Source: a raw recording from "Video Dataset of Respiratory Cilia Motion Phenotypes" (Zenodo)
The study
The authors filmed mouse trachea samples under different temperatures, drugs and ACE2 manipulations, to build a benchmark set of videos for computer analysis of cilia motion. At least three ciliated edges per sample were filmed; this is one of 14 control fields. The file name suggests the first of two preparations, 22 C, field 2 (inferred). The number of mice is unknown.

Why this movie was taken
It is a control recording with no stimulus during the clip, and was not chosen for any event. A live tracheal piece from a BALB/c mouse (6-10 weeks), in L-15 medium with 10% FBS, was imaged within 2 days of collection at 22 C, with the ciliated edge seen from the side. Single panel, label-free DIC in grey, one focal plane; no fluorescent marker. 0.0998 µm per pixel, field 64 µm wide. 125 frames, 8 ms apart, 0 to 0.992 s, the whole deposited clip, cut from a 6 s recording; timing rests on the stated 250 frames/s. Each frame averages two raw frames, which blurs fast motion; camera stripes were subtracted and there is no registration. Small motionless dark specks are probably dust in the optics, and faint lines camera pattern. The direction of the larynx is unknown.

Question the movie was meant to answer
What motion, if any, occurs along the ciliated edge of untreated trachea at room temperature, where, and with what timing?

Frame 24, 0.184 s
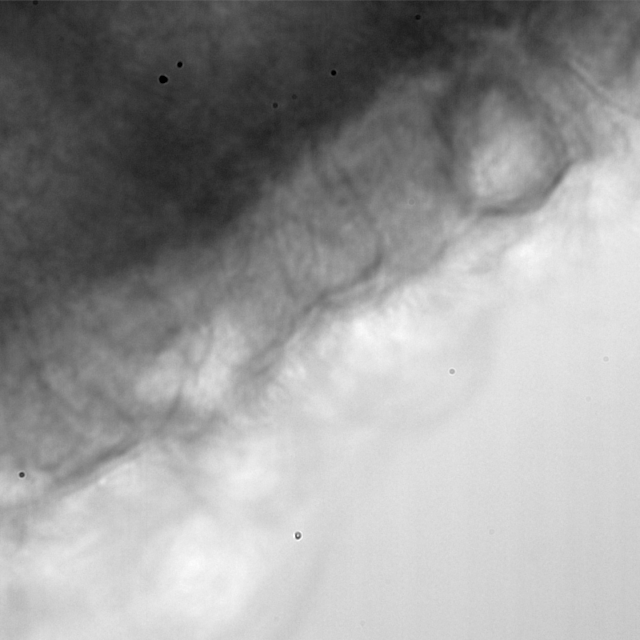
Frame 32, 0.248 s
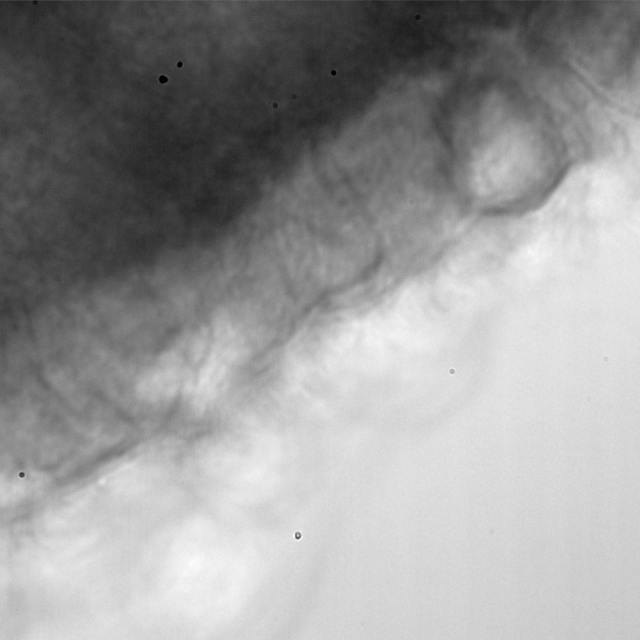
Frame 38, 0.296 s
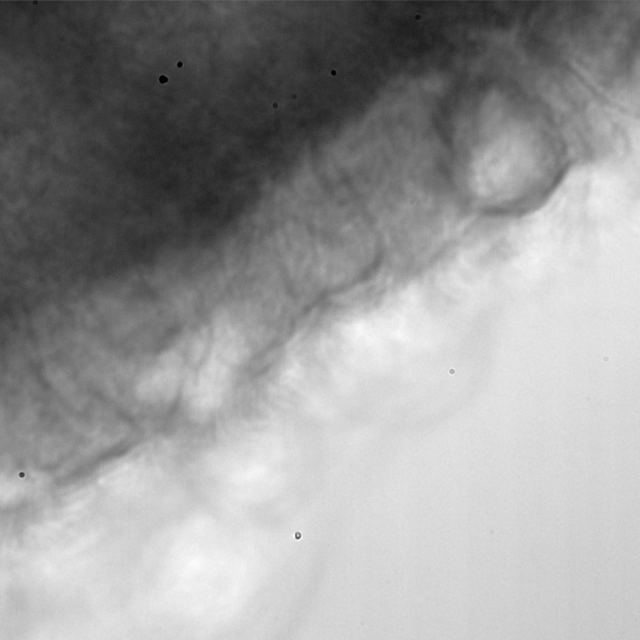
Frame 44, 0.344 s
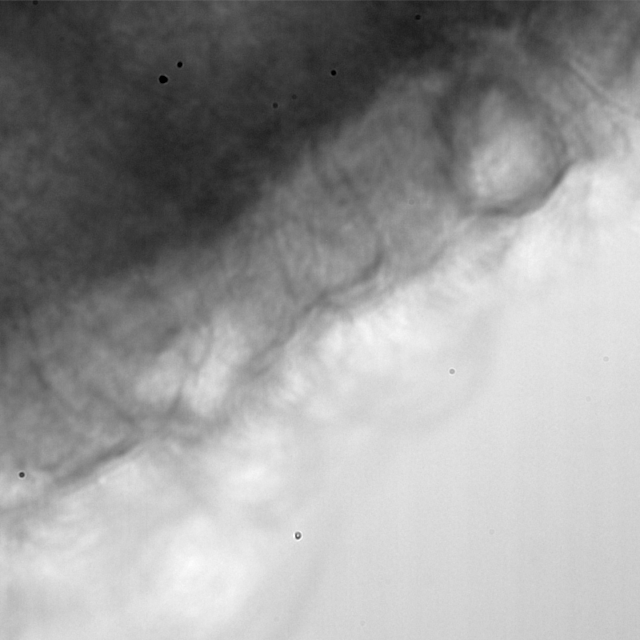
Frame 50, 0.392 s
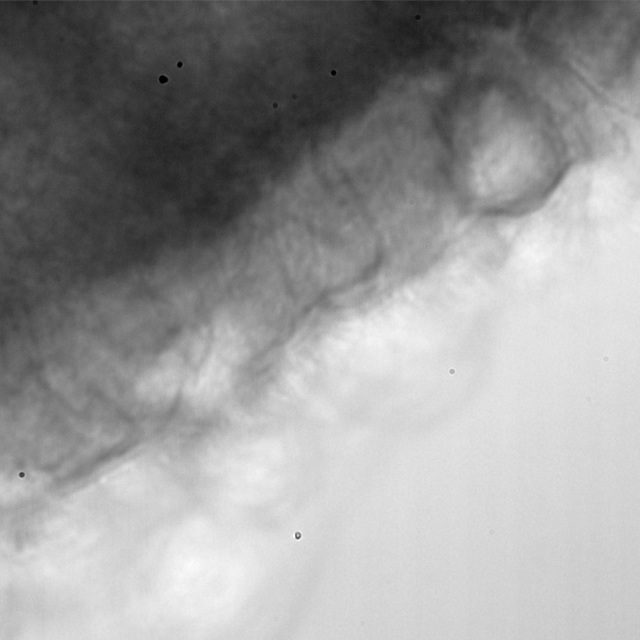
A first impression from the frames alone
Two separated ciliary groups share one slow rhythm with a nearly constant lag, while a faster group beside one of them is not entrained. Seen: the low pose below the patch sets in near 0.160, 0.320, 0.496, 0.656 and about 0.840 s. Visible shafts at the far end follow near 0.200, 0.368-0.376, 0.520-0.536, 0.704 and 0.896 s, so the lag stays at about 40-56 ms over about four cycles of 170-184 ms. A rate difference of half a hertz would have shifted the lag by roughly a third of a cycle, about 60-70 ms. Meanwhile the cilia beside the pale patch, only a few micrometres from the first group, keep 9.6 Hz. Inference: the two slow groups may be phase-locked, through fluid or shared mucus, or through one cell or a coupled cell pair whose surface dips out of focus between them. Chance equality of frequency is the main alternative, because one second covers few cycles. Locking over a distance without locking to a nearer neighbour would not be expected from simple distance-dependent fluid coupling.

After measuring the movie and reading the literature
Two cilia groups match pace; link unproven
In a one-second film of mouse windpipe, two groups of cilia about 18 µm apart beat about 5.6 times per second with a nearly steady lag while cilia beside one group beat faster, but one second is too short to tell whether the two groups are linked or merely have similar rates.

What comes first is a limit: the test this claim needs, following phase for phase slips over many seconds, cannot be run on a 1 s clip. A substitute delay test failed its positive control: known neighbouring cilia in the 7.7 Hz group behave the same as A and F. The coupling question stays open.

What is seen, for one pair of groups in one movie: cilia below the pale patch (A) and at the lower-left end of the edge (F), centres about 18 µm apart, both beat near 5.6 Hz, while cilia beside the patch beat at 9.5 Hz. Their phase difference stays within 0.06 cycle with fine filtering (locking value 0.995) and 0.15 cycle with coarse filtering (0.96); the faster group is not entrained. The groups are not uniform. Of 24 small-block pairs 8 reach 0.95 and 12 fall below 0.75, all using the inner part of F, which fits a higher rate. The halves of A agree less with each other than A does with F. The stretch between is not silent but moves weakly at 4.25 Hz and slips against both.

Is the lag tighter than unlinked cilia would give? Regions from different movies cannot interact. Matched within 0.05 Hz, they reach a median of 0.98 and a maximum of 0.996 with the fine filter. Only 1 of 32 pairs within 0.15 Hz equals A-F, which mildly favours locking. With the coarse filter 33 of 83 do, which does not. The pairs overlap, so these are not exact probabilities.

An equal rate is not rare: the edge is a row of patches, and eight random rates over that range give a non-adjacent match in about half of draws. Alternatively A and F may be parts of one mostly out-of-focus domain: coarse 5.6 Hz signal coherent with F extends over the tissue and includes A, but F itself is not joined to it. This is inference from one focal plane.

Cutting the recording to 1 s could by itself make drifting groups look locked, and side projection can merge depths; frame averaging could not create the rhythm. The nearest opened paper describes frequency patches and local synchrony over 20-30 µm in zebrafish; Volvox flagella lose hydrodynamic locking beyond about two lengths. The dataset record does not discuss phase; its dissertation was not found. Selective locking keeps about 10%. In the full 6 s recordings a 0.1 Hz mismatch would slip 0.6 cycle (inference).

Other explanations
(1) True locking across the gap through fluid or mucus, about 12%. For: fine-filter PLV at the top of the null, drift 0.04-0.08 cycle/s with fine filters; coherence over 20-30 µm exists in zebrafish. Against: the 4.25 Hz stretch between and the 9.5 Hz neighbour do not join; coarse-filter PLV is ordinary; in Volvox, coupling is negligible beyond about 2 flagellar lengths, less than the 18 µm gap if tracheal cilia are about 5-7 µm (general knowledge).
(2) One cell or coupled cell pair dipping out of focus, about 4%. Untested; 18 µm is wide for one tracheal cell (general knowledge), no borders visible.
(3) Optical cross-talk or whole-field motion giving both groups one signal, about 3%. Against: the match remains in fine texture (PLV 0.989-0.996) and much of the edge peaks at other rates.
(4) Display or noise artefact, <1%: spectra and autocorrelation agree.

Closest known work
PMC9940908 (Ringers et al. 2023; opened, passages) is nearest: zebrafish nose and brain cilia beat in frequency patches with local synchrony, coherence falling at about 20 µm (nose) or 30 µm (brain); pixels can share a frequency without coherence. Same: patch mosaic, and equal rate is not proof of synchrony. Differs: species, tissue, view; no locked pair across an unlocked gap in the passages read.
PMC4113993 (Brumley et al. 2014; opened, passages): Volvox flagella lock when close, slip at intermediate spacing, drift beyond about 2 lengths, in about 100 s records. Same question, different organism.
PMC11444503 and PMC6097603, abstracts only: airway metachrony; coupling range in model cilia.
LEFT AS NEW: only the unproven selective locking; the patch mosaic in mouse trachea is another example of a known kind.

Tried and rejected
Edge spectra and kymograph; regional PCA and autocorrelation; phase and coherence maps; block-size cross-movie null (41 pairs within 0.05 Hz, median 0.978, 95th percentile 0.995); band maps, segmentation, chance simulation; bridge map, delay test, residual timing; region-size null and positive controls.
Rejected: delay test (fails its positive control); residual timing correlation (-0.61 to +0.60 with filter, cross-movie pairs -0.77 to 0.85); constant lag alone as proof of locking.
Could not be run: phase slips over 6 s, focus series, cell borders, perturbation.
Processing: averaging raw frame pairs blurs but cannot create a shared rhythm; cutting to 1 s can make unlocked groups look locked; side projection can merge cilia at different depths; narrow filtering inflates PLV, hence the null.

